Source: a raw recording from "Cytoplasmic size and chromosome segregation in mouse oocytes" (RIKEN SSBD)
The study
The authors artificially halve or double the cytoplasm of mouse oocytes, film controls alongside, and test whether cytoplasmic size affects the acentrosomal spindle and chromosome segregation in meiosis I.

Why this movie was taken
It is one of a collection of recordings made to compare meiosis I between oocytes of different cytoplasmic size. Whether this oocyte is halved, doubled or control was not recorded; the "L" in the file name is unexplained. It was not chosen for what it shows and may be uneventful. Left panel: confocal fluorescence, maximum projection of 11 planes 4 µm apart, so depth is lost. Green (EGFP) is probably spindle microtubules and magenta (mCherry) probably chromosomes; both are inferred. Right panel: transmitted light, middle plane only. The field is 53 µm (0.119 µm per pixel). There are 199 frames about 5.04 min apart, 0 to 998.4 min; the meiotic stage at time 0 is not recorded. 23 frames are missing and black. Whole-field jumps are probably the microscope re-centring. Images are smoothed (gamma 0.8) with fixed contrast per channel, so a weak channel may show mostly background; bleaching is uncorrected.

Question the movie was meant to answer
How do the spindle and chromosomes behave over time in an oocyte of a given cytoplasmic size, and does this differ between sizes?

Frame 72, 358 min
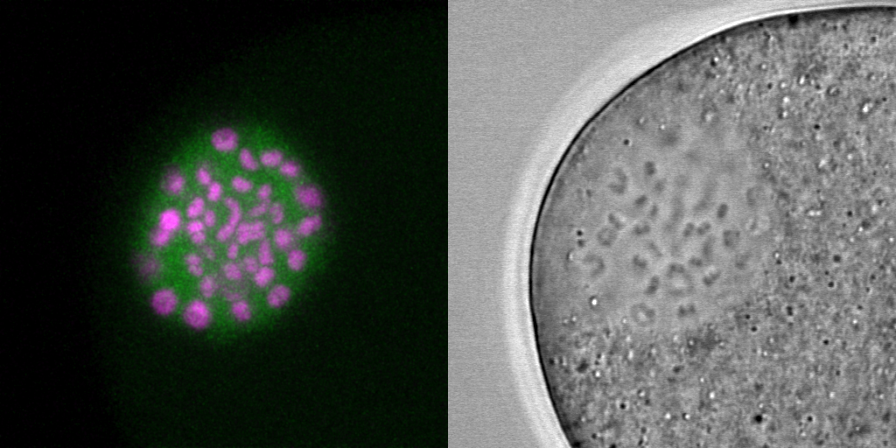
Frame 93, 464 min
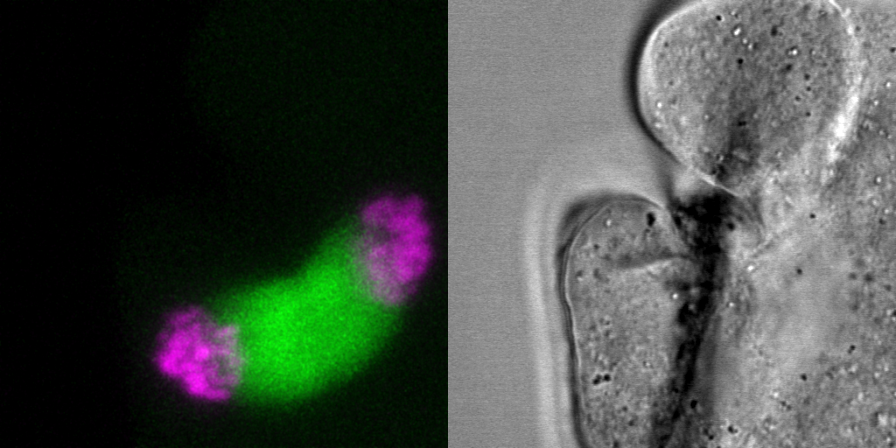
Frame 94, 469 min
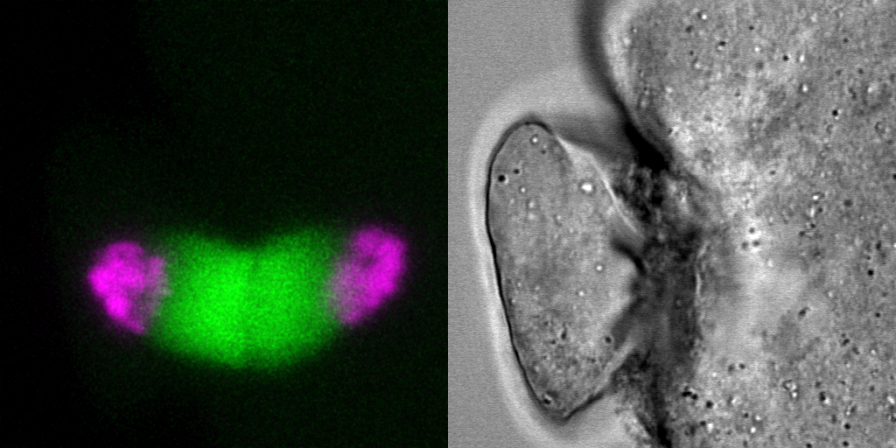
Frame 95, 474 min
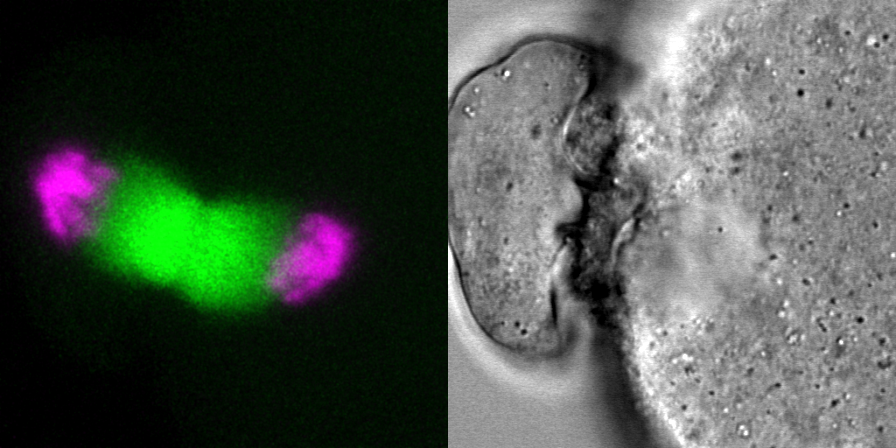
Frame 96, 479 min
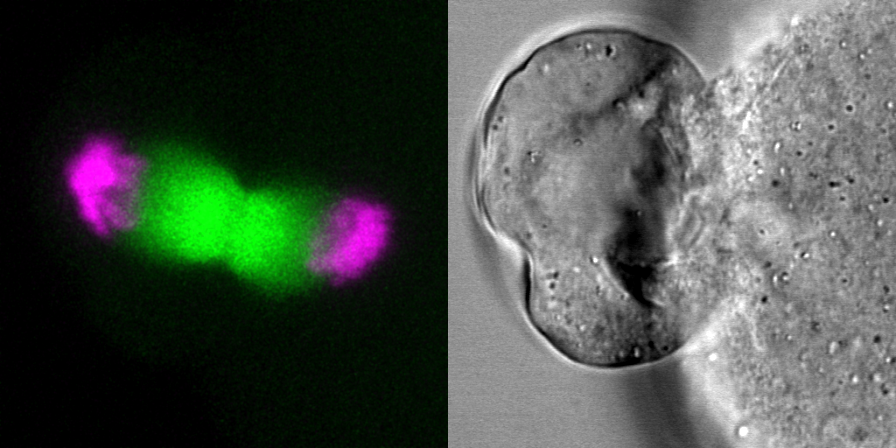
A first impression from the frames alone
A few rounded, apparently unstretched bodies sit at the plate edge minutes before anaphase. Seen: at 398-424 min most bivalents are rods stretched along the spindle axis, but about three or four at one margin are compact and round. Homologues separate between 439 and 444 min. Inference: these may lack bipolar tension, so anaphase may have started with incompletely bi-oriented bivalents, as a checkpoint diluted in large cytoplasm might allow. They could instead be bivalents seen end-on at the curved rim. The notes treat the plate as uniformly aligned.

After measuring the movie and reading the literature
Round chromosome pairs at plate edge before anaphase
In one mouse egg cell that seems to carry two cells' worth of chromosomes, pairs at the rim of the array look rounder than inner pairs shortly before division, but flattened images cannot show whether they lack tension, and the two chromosome sets parted evenly with none seen left behind.

What the claim needs and could not be given comes first: stretch in depth, kinetochore attachment and tracking into anaphase are all missing, because the movie is a maximum projection and frames 87 and 90-92 are black. Lack of tension is therefore untested.

What is seen, in one oocyte and one anaphase, is that bodies on the rim of the plate look rounder than inner ones. This holds in 5 of 5 valid frames from 413 to 438 min (axial/transverse 1.06 vs 1.29), though another segmentation reverses it in frame 84 and a shape-versus-radius test near anaphase is close to flat. The bodies are on several sides, not one, and rim bodies were already rounder from about 250 min.

Projection could have produced part of this. The apparent spindle length grows from 24 to 29 um, as if the spindle rotated, inner rods overlap, and rod ends are counted as rim. Some upper-margin bodies leave little trace in the single transmitted-light plane. But a direct test came out against projection as the whole explanation: roundness is unrelated to that texture (rho 0.05, 51 objects), and 27 of 35 round bodies have texture. The contrast is also clearest in the more side-on spindles.

It repeats in 1 of 3 other movies: L45 in 7 of 7 frames, but not L3 (4 of 9) or L15 (4 of 10). Because L45 is an oocyte with one germinal vesicle, the contrast is not special to this cell. Cell sizes are unrecorded, so nothing can be said about size.

No failure follows. In frame 89 the two sets have similar signals, 4698 and 4563, and the gap is empty. Both homologues of one bivalent could still have gone the same way.

Checkpoint dilution fits this cell poorly: it begins with two germinal vesicles and shows about 36-43 bodies, so nuclear content seems doubled with the cytoplasm. That is inference.

I favour a mixture of projection and ordinary late stretching of outer bivalents (about 75%), over non-biorientation at anaphase (about 17%). The source abstract already reports anaphase with misaligned chromosomes in large cytoplasm; the paper could not be opened. The nearest opened paper, PMC12457643, finds outer bivalents unstretched in a Kif11 mutant and cites earlier inner stretching in oocytes, but reports no bias in control metaphase. Opened papers also cite tolerance of a few misaligned bivalents. The appearance is real, its cause undetermined, and the general idea known.

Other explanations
1. First reader's reading: anaphase began with non-bioriented bivalents (about 17%); checkpoint dilution as the reason, under 5%. For: rounded shape and off-equator position up to the last frame before separation; many round bodies are not explained by depth. Against: balanced sets and an empty midzone at frame 89 (1 of 1 anaphase), which does not exclude both homologues going one way. Against dilution in this cell: two germinal vesicles in one cytoplasm at frames 1 and 5 and about 36-43 bodies in frames 50-72, so nuclear content appears doubled (inference). 
2. Pure segmentation or noise: about 5%; bodies are visible by eye in consecutive frames, but the size of the rim-inner difference depends on the segmentation. 
3. Univalents: under 3%; the upper-left body (8-10 um2) is as large as or larger than neighbouring bivalents.

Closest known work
Nearest opened: PMC12457643 (passages). Kif11-haploinsufficient mouse oocytes stretch bivalents in the inner but not outer equator; it cites Takenouchi et al 2024 (not available, not opened) for inner chromosomes stretching earlier than outer in oocytes. Same: outer less stretched. Differs: 3D kinetochore distances, mutant; controls unbiased by metaphase. 
PMC5665484 (passages): cites studies in which the oocyte checkpoint does not respond to a few non-bioriented bivalents; differs: DNA damage study. 
PMC3898714 (passages): meiosis I unaffected by rare misaligned bivalents; differs: cohesin study. 
PMC3220673 (passages): one bivalent keeps the checkpoint active in half-oocytes, size proposed to matter; differs: no fused oocytes or bivalent shape. 
PMC11423871 (passages): outer ring of about 15 mostly radially oriented chromosomes; concerns arrangement, not stretch. 
PMC12800424 (passages): ploidy-to-cytoplasm ratio in embryos, not meiosis I. 
Left as new: only that the contrast appears in an apparently two-nucleus oocyte (n = 1), with no mechanism.

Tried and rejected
Out-of-plane position as the full explanation: came out against (rho 0.05, n 51). Area or aspect ratio vs radius as a clean test near anaphase: no separation after frame 76. Replication: 1 of 3; an earlier per-frame comparison had mixed signs. My earlier by-eye statement that L3 and L15 repeat it and L45 hardly does is withdrawn. Tracking into anaphase: blocked by black frames. A detached body on the oocyte side in frames 106-115: no separate body is evident by frame 117, the set is partly cut by the frame edge, and it cannot be linked to frame 88. Counting chromosomes in frames 196-199: too crowded.

